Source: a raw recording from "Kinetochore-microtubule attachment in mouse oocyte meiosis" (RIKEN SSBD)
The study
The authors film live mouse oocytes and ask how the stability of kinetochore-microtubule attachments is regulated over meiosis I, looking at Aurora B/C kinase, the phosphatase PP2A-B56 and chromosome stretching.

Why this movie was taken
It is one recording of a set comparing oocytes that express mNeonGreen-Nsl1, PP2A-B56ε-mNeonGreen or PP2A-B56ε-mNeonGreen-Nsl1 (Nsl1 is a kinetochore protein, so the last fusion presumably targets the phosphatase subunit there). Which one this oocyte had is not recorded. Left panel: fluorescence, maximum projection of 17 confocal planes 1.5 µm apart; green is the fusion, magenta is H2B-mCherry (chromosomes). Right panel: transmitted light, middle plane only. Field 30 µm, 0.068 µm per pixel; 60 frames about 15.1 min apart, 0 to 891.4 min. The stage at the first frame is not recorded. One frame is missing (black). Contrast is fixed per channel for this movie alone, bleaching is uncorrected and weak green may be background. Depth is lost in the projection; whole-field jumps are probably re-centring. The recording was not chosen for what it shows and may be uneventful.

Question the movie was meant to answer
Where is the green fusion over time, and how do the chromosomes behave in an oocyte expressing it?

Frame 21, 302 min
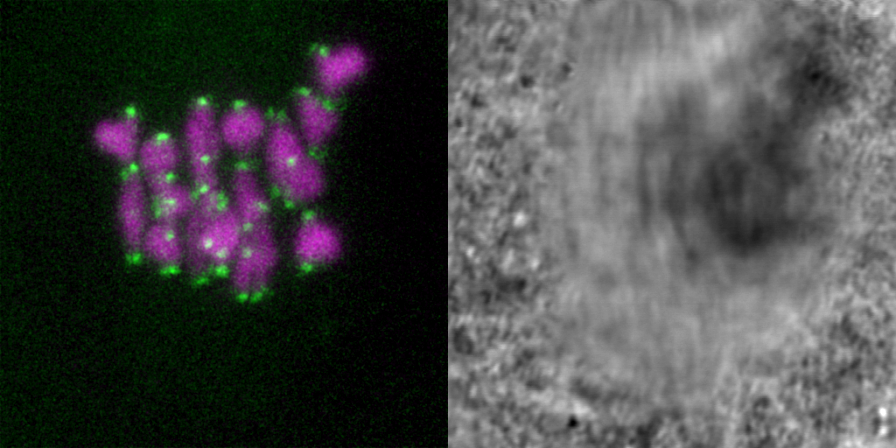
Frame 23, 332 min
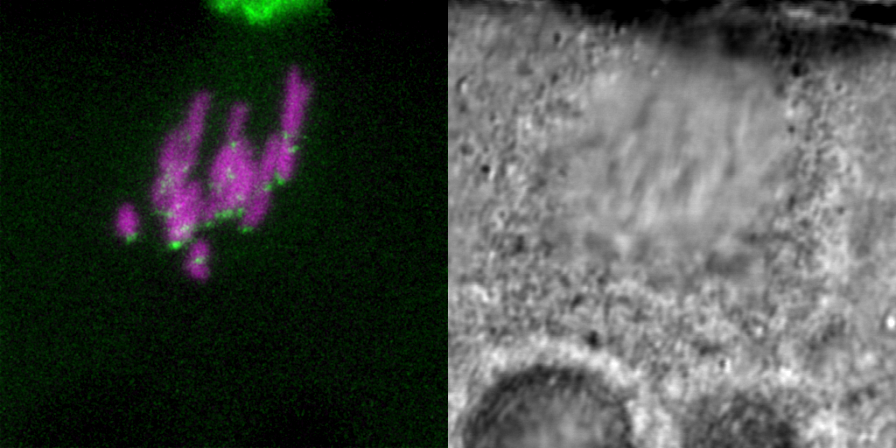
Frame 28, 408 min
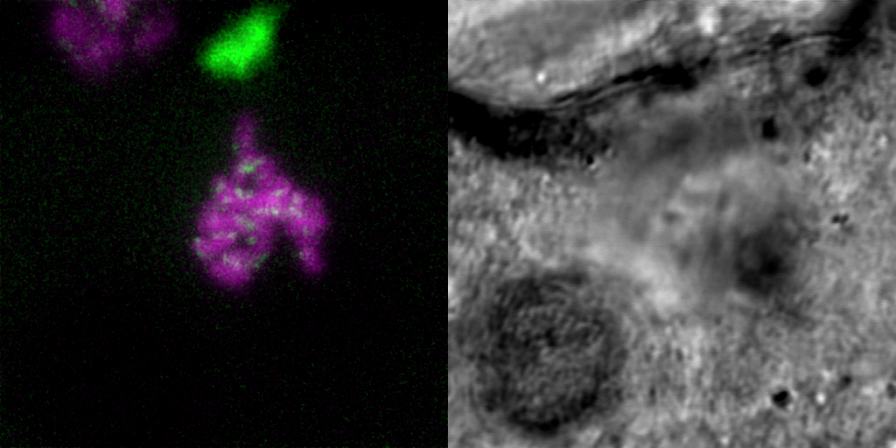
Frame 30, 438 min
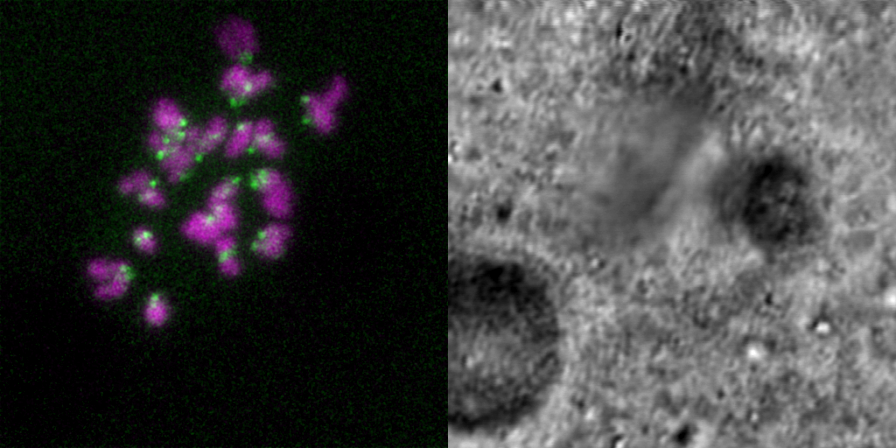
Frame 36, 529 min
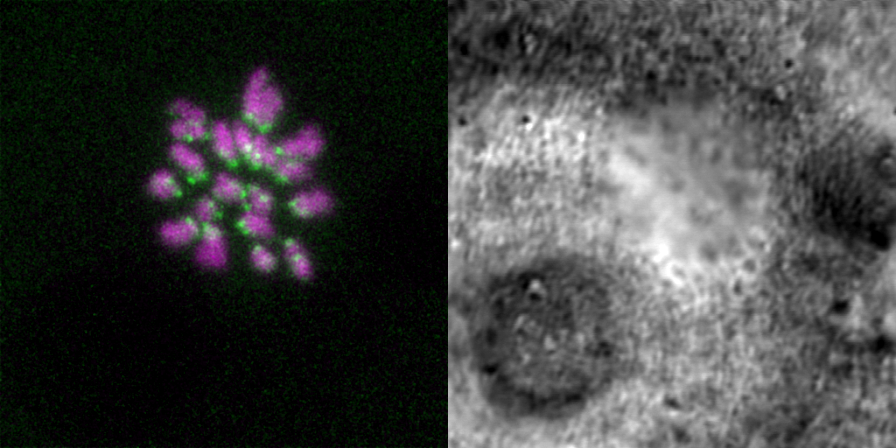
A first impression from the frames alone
The fusion forms a very bright chromatin-free midzone and midbody structure at anaphase I while kinetochore puncta dim. Seen: at 332 min a broad H2B-free fusion band lies at the cell edge, far brighter than any kinetochore. It narrows by 347 min and at 408 min sits between the two chromosome sets, while puncta on the retained set weaken. Known: PP2A-B56 acts at the anaphase central spindle in other cells, whereas Nsl1 is a core kinetochore protein and is not expected there. Inference: a B56-bearing fusion moves to the midzone, where phosphatase could oppose Aurora B/C or control cytokinesis. Trapping of overexpressed protein in the dense midbody is an alternative, and the structure's microtubules are unlabelled.

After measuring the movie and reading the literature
Bright green disc between separating egg chromosomes
As mouse eggs push out their first polar body, in three of four recordings the green fusion builds a bright chromosome-free disc between the separating chromosomes; the fourth, with clear kinetochore dots, shows no disc at that time but has a much dimmer green body beside the polar body hours later.

Untested first: which construct each oocyte carries, free mNeonGreen, microtubules and depth. These limit cause and mechanism.

What is seen is firm. In this oocyte, within one 15-min interval of chromosome separation, a broad chromatin-poor green band appears at the cell edge (frame 23); by 408 min it is a 6 x 4 um body between the chromosome sets. At 332 min it equals the brightest kinetochore rather than far exceeding it, and the narrowing is confounded by cropping. A bright disc forms in 3 of 4 oocytes. In L17 it is fibrous and spans the gap at 11 um separation; in L19 it is faint at 16.5 um, a saturated plate on the egg/polar-body boundary at 21.9 um, then a ball.

The fourth, L2, has bright puncta but background-level green across the gap at 18.4 um and no focus at about 26 um. I first read this as total absence. A further check narrowed that: from frame 43 to 51, about 3.5 h after anaphase, L2 has a dim chromatin-free body beside the polar body, about as bright as egg cytoplasm and well below the puncta. It may be a midbody remnant or a cytoplasmic fragment. So L2 lacks the bright anaphase disc, but weak trapping of a disc-negative fusion is possible, and with one negative oocyte a disc outside the stack is not excluded.

The best reading is that B56 carries the fusion to the midzone (0.65), by analogy with the KIF4A-B56 central-spindle pool and Cyk4 at the midbody in human cells and C. elegans oocyte anaphase I (the nearest result). Assigning constructs from appearance is inference; file names list only two of the three.

The puncta do dim (0.41 to 0.08, back to 0.39 by frame 30). Movement from kinetochores to midzone is not supported as the main source: the disc holds more than twice the summed metaphase puncta in the two oocytes compared, and L2 loses 62% without an anaphase disc. Against me, all three disc-positive oocytes lose more, 76-80%, so some transfer is possible; chromosome clumping and projection also contribute.

The projection could superimpose objects or hide one outside the stack, but would not produce an anaphase-timed disc in three oocytes. Function is untested: polar bodies form either way. The source abstract does not mention this; its full text was unavailable. I call it a new case of a known kind. The construct key for these four oocytes would settle most of it.

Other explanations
1. Trapping of any overexpressed mNeonGreen fusion in the dense midbody: about 0.2 (raised). For: overexpression; L2's late body shows that some green collects or persists there with a presumed non-disc construct. Against: L2's body is at cytoplasm level and below puncta, whereas the discs reach or exceed puncta; in L17 the disc is fibrous across the gap before compaction.
2. All four oocytes share a construct and L2's disc was missed through depth or low expression: about 0.12. For: n=1; a body appears later, which could have been outside the stack; contrast scaled per movie. Against: both sets, puncta and cytoplasm are imaged at frame 29 over a 24 um stack.
3. Red bleed-through, debris or autofluorescence: about 0.02. Against: little H2B beneath; onset at chromosome separation in 3 of 3 positives.
4. (Separate question, not exclusive) puncta dim because protein moves to the midzone as the main source: about 0.1. For: larger loss in 3 of 3 disc-positive oocytes. Against: mass comparison, L2 dimming, clumping and depth.
5. A function in opposing Aurora B/C or in cytokinesis: untested; polar bodies form in disc-positive and disc-negative oocytes.

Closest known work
Nearest opened: PMC7787666, C. elegans oocyte meiosis I. PP2A scaffold PAA-1 and B56 subunits PPTR-1/2 concentrate in the central spindle at anaphase I through the BUB-1 LxxIxE motif. Same: B56 at an oocyte anaphase I central spindle. Differs: worm; PAA-1 signal disappears by late anaphase. Left as new: mouse, B56-epsilon (if the construct is right), persistence into the polar-body midbody.
PMC5586252 (opened): PP2A-B' binds Cyk4, a midbody protein, and affects cytokinesis; cites Bastos 2014 for midzone length control.
PMC4274259 (Bastos 2014, KIF4A and PP2A-B56 at the anaphase central spindle): tried, not open; known only from its title and citing papers.
PMC7108865 (opened) and PMC12357305 (review, opened): KIF4A-B56 at the central spindle; the review proposes redirection of B56 in anaphase.
PMC5268449 (opened): Kif4 in mouse oocytes; passages read discuss PP2A but do not image B56.
PMC7072534 (opened): mouse oocyte PP2A-B56 review; no midzone pool in passages read.
PMC6398977 (opened): B56 isoforms; only hit for these terms was the Bastos citation.

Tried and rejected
My first statement that L2 has no midzone or midbody signal at all: withdrawn after checks found its late dim body. Narrowing at 347 min: object cropped. Bleed-through: little H2B below the object. Transfer as main source: mass comparison and L2 dimming. Cross-movie absolute brightness: not used, contrast is set per movie. The automated big-object detector missed visible discs in main 24/26, L17 34-35 and L19 28-31 (cropping, red overlap), so its 'none' in L2 was not used as evidence; gap profiles and off-chromosome maxima were. The disc and polar-body set lie at different depths, so projection can overlay objects and alter apparent brightness: it can add the boundary overlap and puncta dimming, but could not create a disc from nothing in 3 oocytes; it could hide one in L2 only if the midzone lay outside the 24 um stack.

